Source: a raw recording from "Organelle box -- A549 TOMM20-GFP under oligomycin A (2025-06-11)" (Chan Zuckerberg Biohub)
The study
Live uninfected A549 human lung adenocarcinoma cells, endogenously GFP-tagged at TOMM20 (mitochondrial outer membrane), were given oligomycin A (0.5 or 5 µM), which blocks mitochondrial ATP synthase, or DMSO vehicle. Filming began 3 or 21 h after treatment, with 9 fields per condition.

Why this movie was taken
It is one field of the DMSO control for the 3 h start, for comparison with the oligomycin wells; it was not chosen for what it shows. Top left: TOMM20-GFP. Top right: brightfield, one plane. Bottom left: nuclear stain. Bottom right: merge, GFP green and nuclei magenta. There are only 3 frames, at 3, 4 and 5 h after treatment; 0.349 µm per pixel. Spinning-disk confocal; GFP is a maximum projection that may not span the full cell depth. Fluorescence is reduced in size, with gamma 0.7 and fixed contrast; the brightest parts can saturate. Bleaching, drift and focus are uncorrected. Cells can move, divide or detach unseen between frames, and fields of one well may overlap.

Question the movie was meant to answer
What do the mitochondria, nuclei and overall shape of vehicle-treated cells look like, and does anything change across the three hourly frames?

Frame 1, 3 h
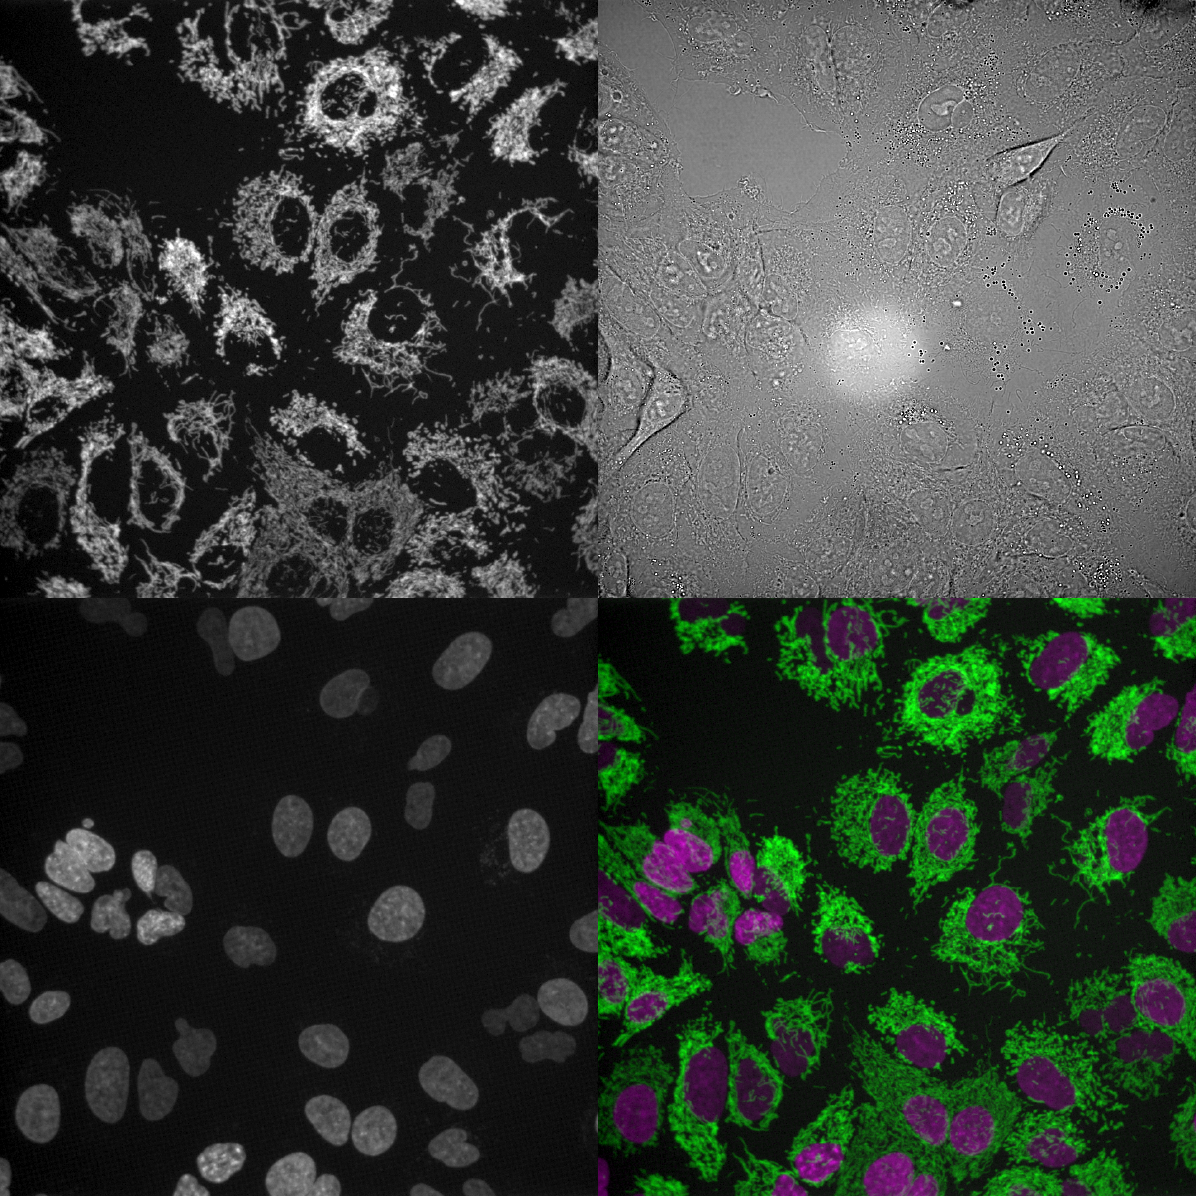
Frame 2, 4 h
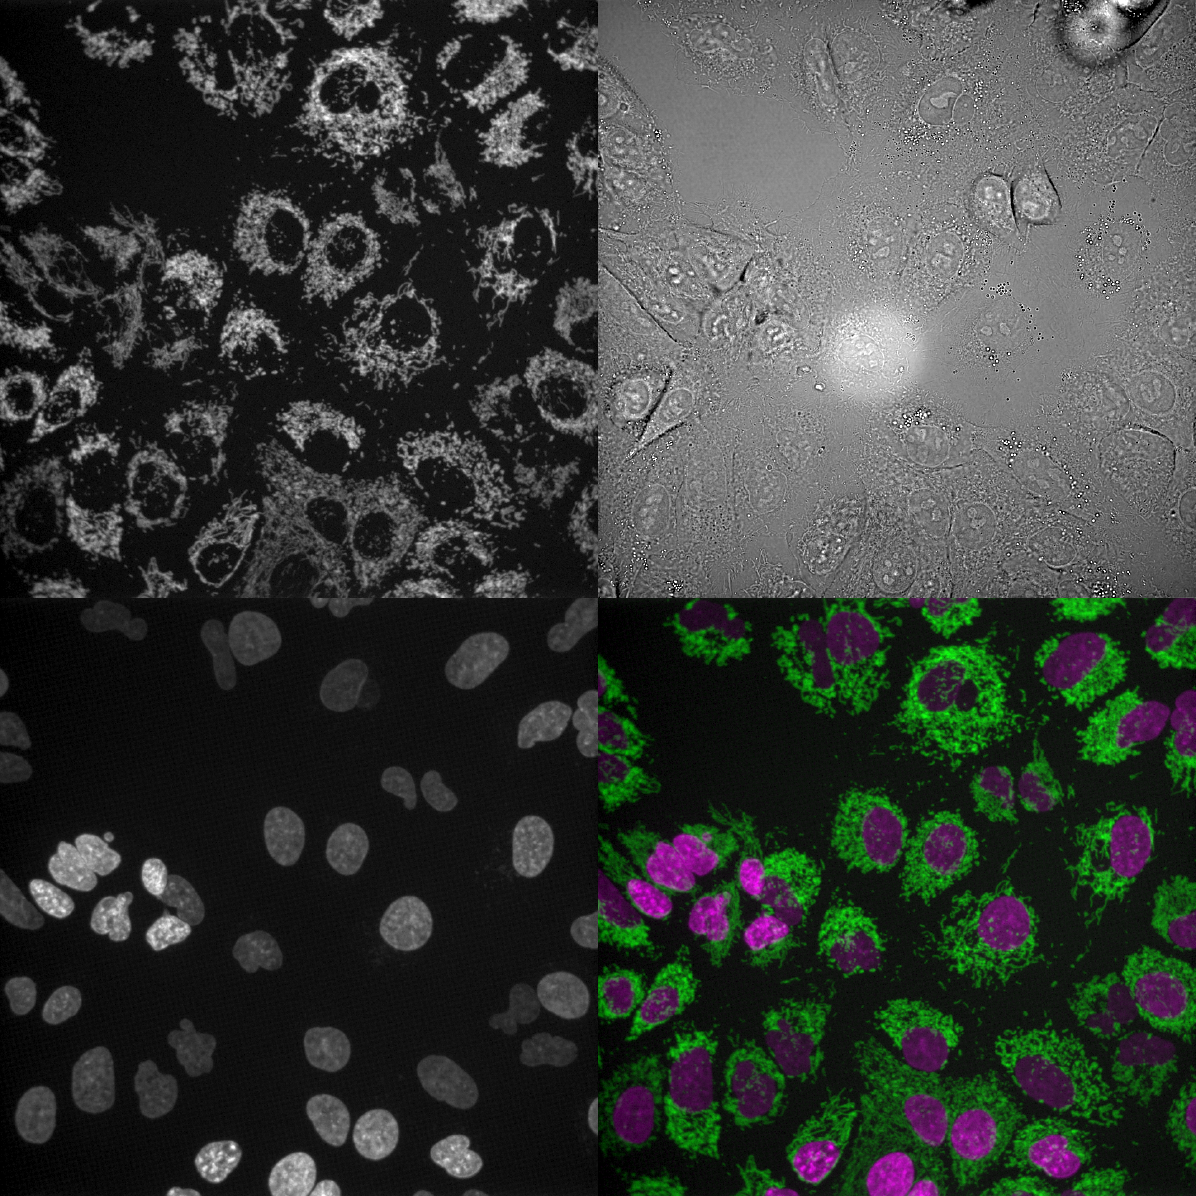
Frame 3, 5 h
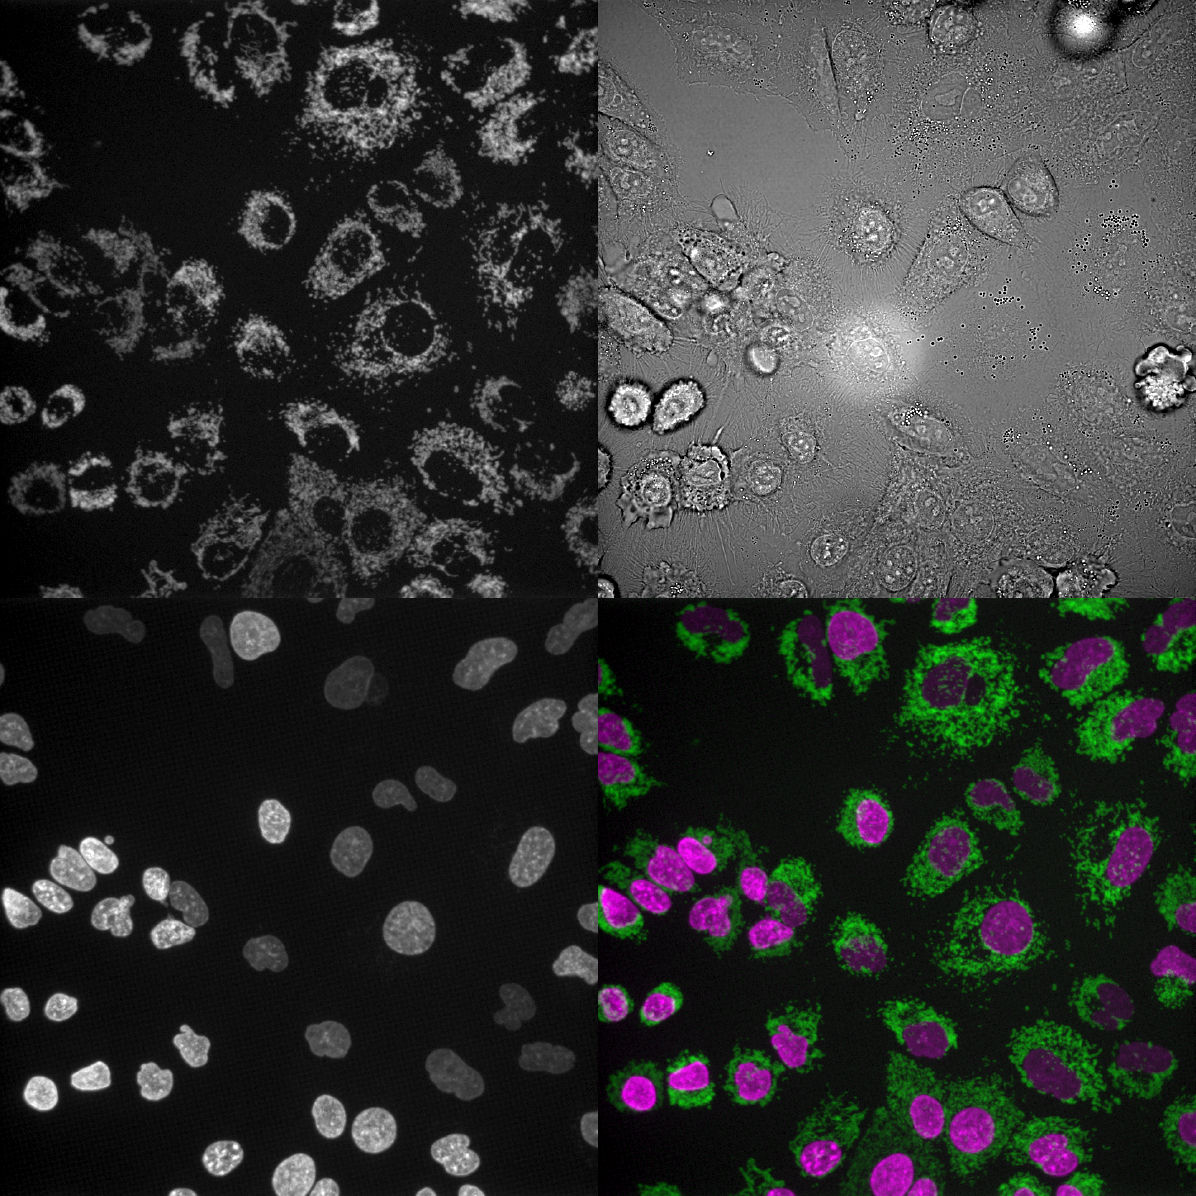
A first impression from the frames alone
Vehicle-treated cells contract in an abrupt, patchy, cell-by-cell way. Frames: between 4 and 5 h, spread cells beside the cluster and along the lower edge pull in, leave retraction fibres, and their mitochondria pack around smaller, brighter nuclei. Of two cells side by side above the centre with similar nuclei at 3-4 h, one rounds with a small bright nucleus while the other stays spread with a dim nucleus. Knowledge: rounding follows when actomyosin tension exceeds adhesion. Inference: neighbouring cells under the same light, dye and vehicle cross a threshold individually, with local clustering that could reflect shared mechanics, secreted signals or lineage. This matters because it occurs without oligomycin and could be mistaken for a drug effect.

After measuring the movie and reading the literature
Untreated cells shrink patchily; filming stress suspected
In untreated control cells, 9 of 31 tracked nuclei shrank by over a quarter between the second and third hourly pictures as cells pulled in beside neighbours that stayed flat; drug wells did this too but one other control field hardly did, so filming or handling stress is suspected but untested.

The cause of this contraction is untested. No dark, undyed or medium-only field exists here, and the one cell-level test of light dose available, GFP loss per cell, came out against it.

The contraction itself is plainly there. At 3 and 4 h the vehicle-treated cells are flat; by 5 h many at the left, lower left and edges, and one above the centre, have pulled in, leaving retraction fibres, with mitochondria packed round the nucleus. Nine of 31 tracked nuclei lost over a quarter of their area between 4 and 5 h, against 1 of 31 in the hour before. In the pair above the centre one nucleus fell from 250 to 166 µm² and its mean dye rose 2.9-fold; its neighbour hardly changed. Twelve nuclei filmed again in field 002000 agree, so it is not measuring noise. Projection could exaggerate mitochondrial packing and GFP loss, but the single brightfield plane shows the contraction independently.

The interpretation holds in part. Response is cell by cell and patchy, and needs no oligomycin. Abruptness cannot be judged from hourly frames, and area change looks like one broad distribution. Shrinking and brightening usually go together (6 of 9) but not always. Influence between neighbours is weakly supported: area clustering disappears once field-wide trends are removed, and density predicts nothing; only brightness stays clustered.

Other movies point to the session without proving it. Five of five opened 3 h-start movies contract in the same hour, vehicle or drug; the one 21 h vehicle field has 1 of 23. Two of the five overlap. Across four DMSO movies, more GFP loss beforehand goes with more contraction, but 5 µM oligomycin breaks that order. In the strip filmed twice, 10 of 20 nuclei shrank against 4 of 29 outside. GFP loss there is greater in the main movie but not significantly in 002000. Contraction also occurs in 002000's lower left and most of all in 001001, where no overlap was found, and strip and position are confounded. A disturbance between 4 and 5 h remains possible; a bubble-like object appears at 4 h.

Rounding with retraction fibres after loss of adhesion (PMC10165398) and short-wavelength light damage (PMC4611486) are known; the record reports nothing for these wells. What is left is a caution: in the three DMSO 3 h fields opened, the 5 h frame is not a quiet baseline, so contraction alone should not be credited to oligomycin. Ballooning in the single 5 µM field looks different. The decisive test is vehicle fields left unilluminated and undyed, photographed once at 5 h.

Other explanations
1. A single handling, medium, temperature or bubble event between 4 and 5 h (about 20% as sole cause). For: same interval in 5 of 5 3 h-start movies; a large out-of-focus object, perhaps a bubble, at top right from 4 h. Against: fractions differ between fields and 0 of 15 nuclei right of the strip shrank, though unequal thresholds would allow that. Not testable here.
2. Local coupling by mechanics, secreted signals or lineage (first reader; about 10%). For: area change clusters within 30 µm (Moran I 0.26, p=0.029); brightness change remains clustered after detrending (0.34, p=0.012). Against: area clustering vanishes on detrending (-0.05, p=0.58); density (rho -0.12, p=0.40) and nearest neighbour (p=0.16) predict nothing; Moran p=0.18 in 001001.
3. Dye load (about 10% as main factor). For: integrated dye at 4 h, mosaic rho -0.32, p=0.024; 0.5 µM oligomycin -0.61. Against: no relation with mean dye in any DMSO field; earlier dye rise does not forecast shrinkage; larger nuclei shrink more in several fields, a confounder and possibly regression to the mean.
4. DMSO toxicity or mitotic rounding (under 5%). Against: 1 of 23 at 21 h; interphase-like nuclei. Wells differ in other ways.

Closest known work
Nearest, opened: PMC10165398: interphase HeLa cells losing adhesion round through ROCK/actomyosin and leave retraction fibres. Same form; trigger was Accutase, not imaging.
Nearest for cause, opened: PMC4611486: 405 nm light is the most damaging tested, with cytoskeletal and membrane damage and only part of the population dying; far higher doses, other cell lines.
Also opened: PMC11468280, Hoechst and exposure limits; PMC8718804, blue light alters PC3 motility; PMC5113006, A549 cells differ in ABCG2 efflux of Hoechst 33342 (our dye is unnamed); PMC11567556, phototoxicity in organoids. Only passages of each were read.
Not opened: PMC11853634, phototoxic mitochondrial artefact in fibroblasts.
Left as new: only that these particular vehicle wells contract patchily by the third hourly frame, a caution for users of this dataset.

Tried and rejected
Density and nearest-neighbour distance: no prediction. Dye rise at 3-4 h as forerunner: none for shrinkage in any movie. Measuring error: excluded for 12 twice-filmed nuclei. Overlap of main with 001001: no credible match. Per-cell GFP loss: no prediction. Double exposure as the whole explanation: insufficient (002000 lower left, 001001). Bimodal brightness as proof of a threshold: rejected, since it recurs weakly in the 21 h control and hardly in 001001.

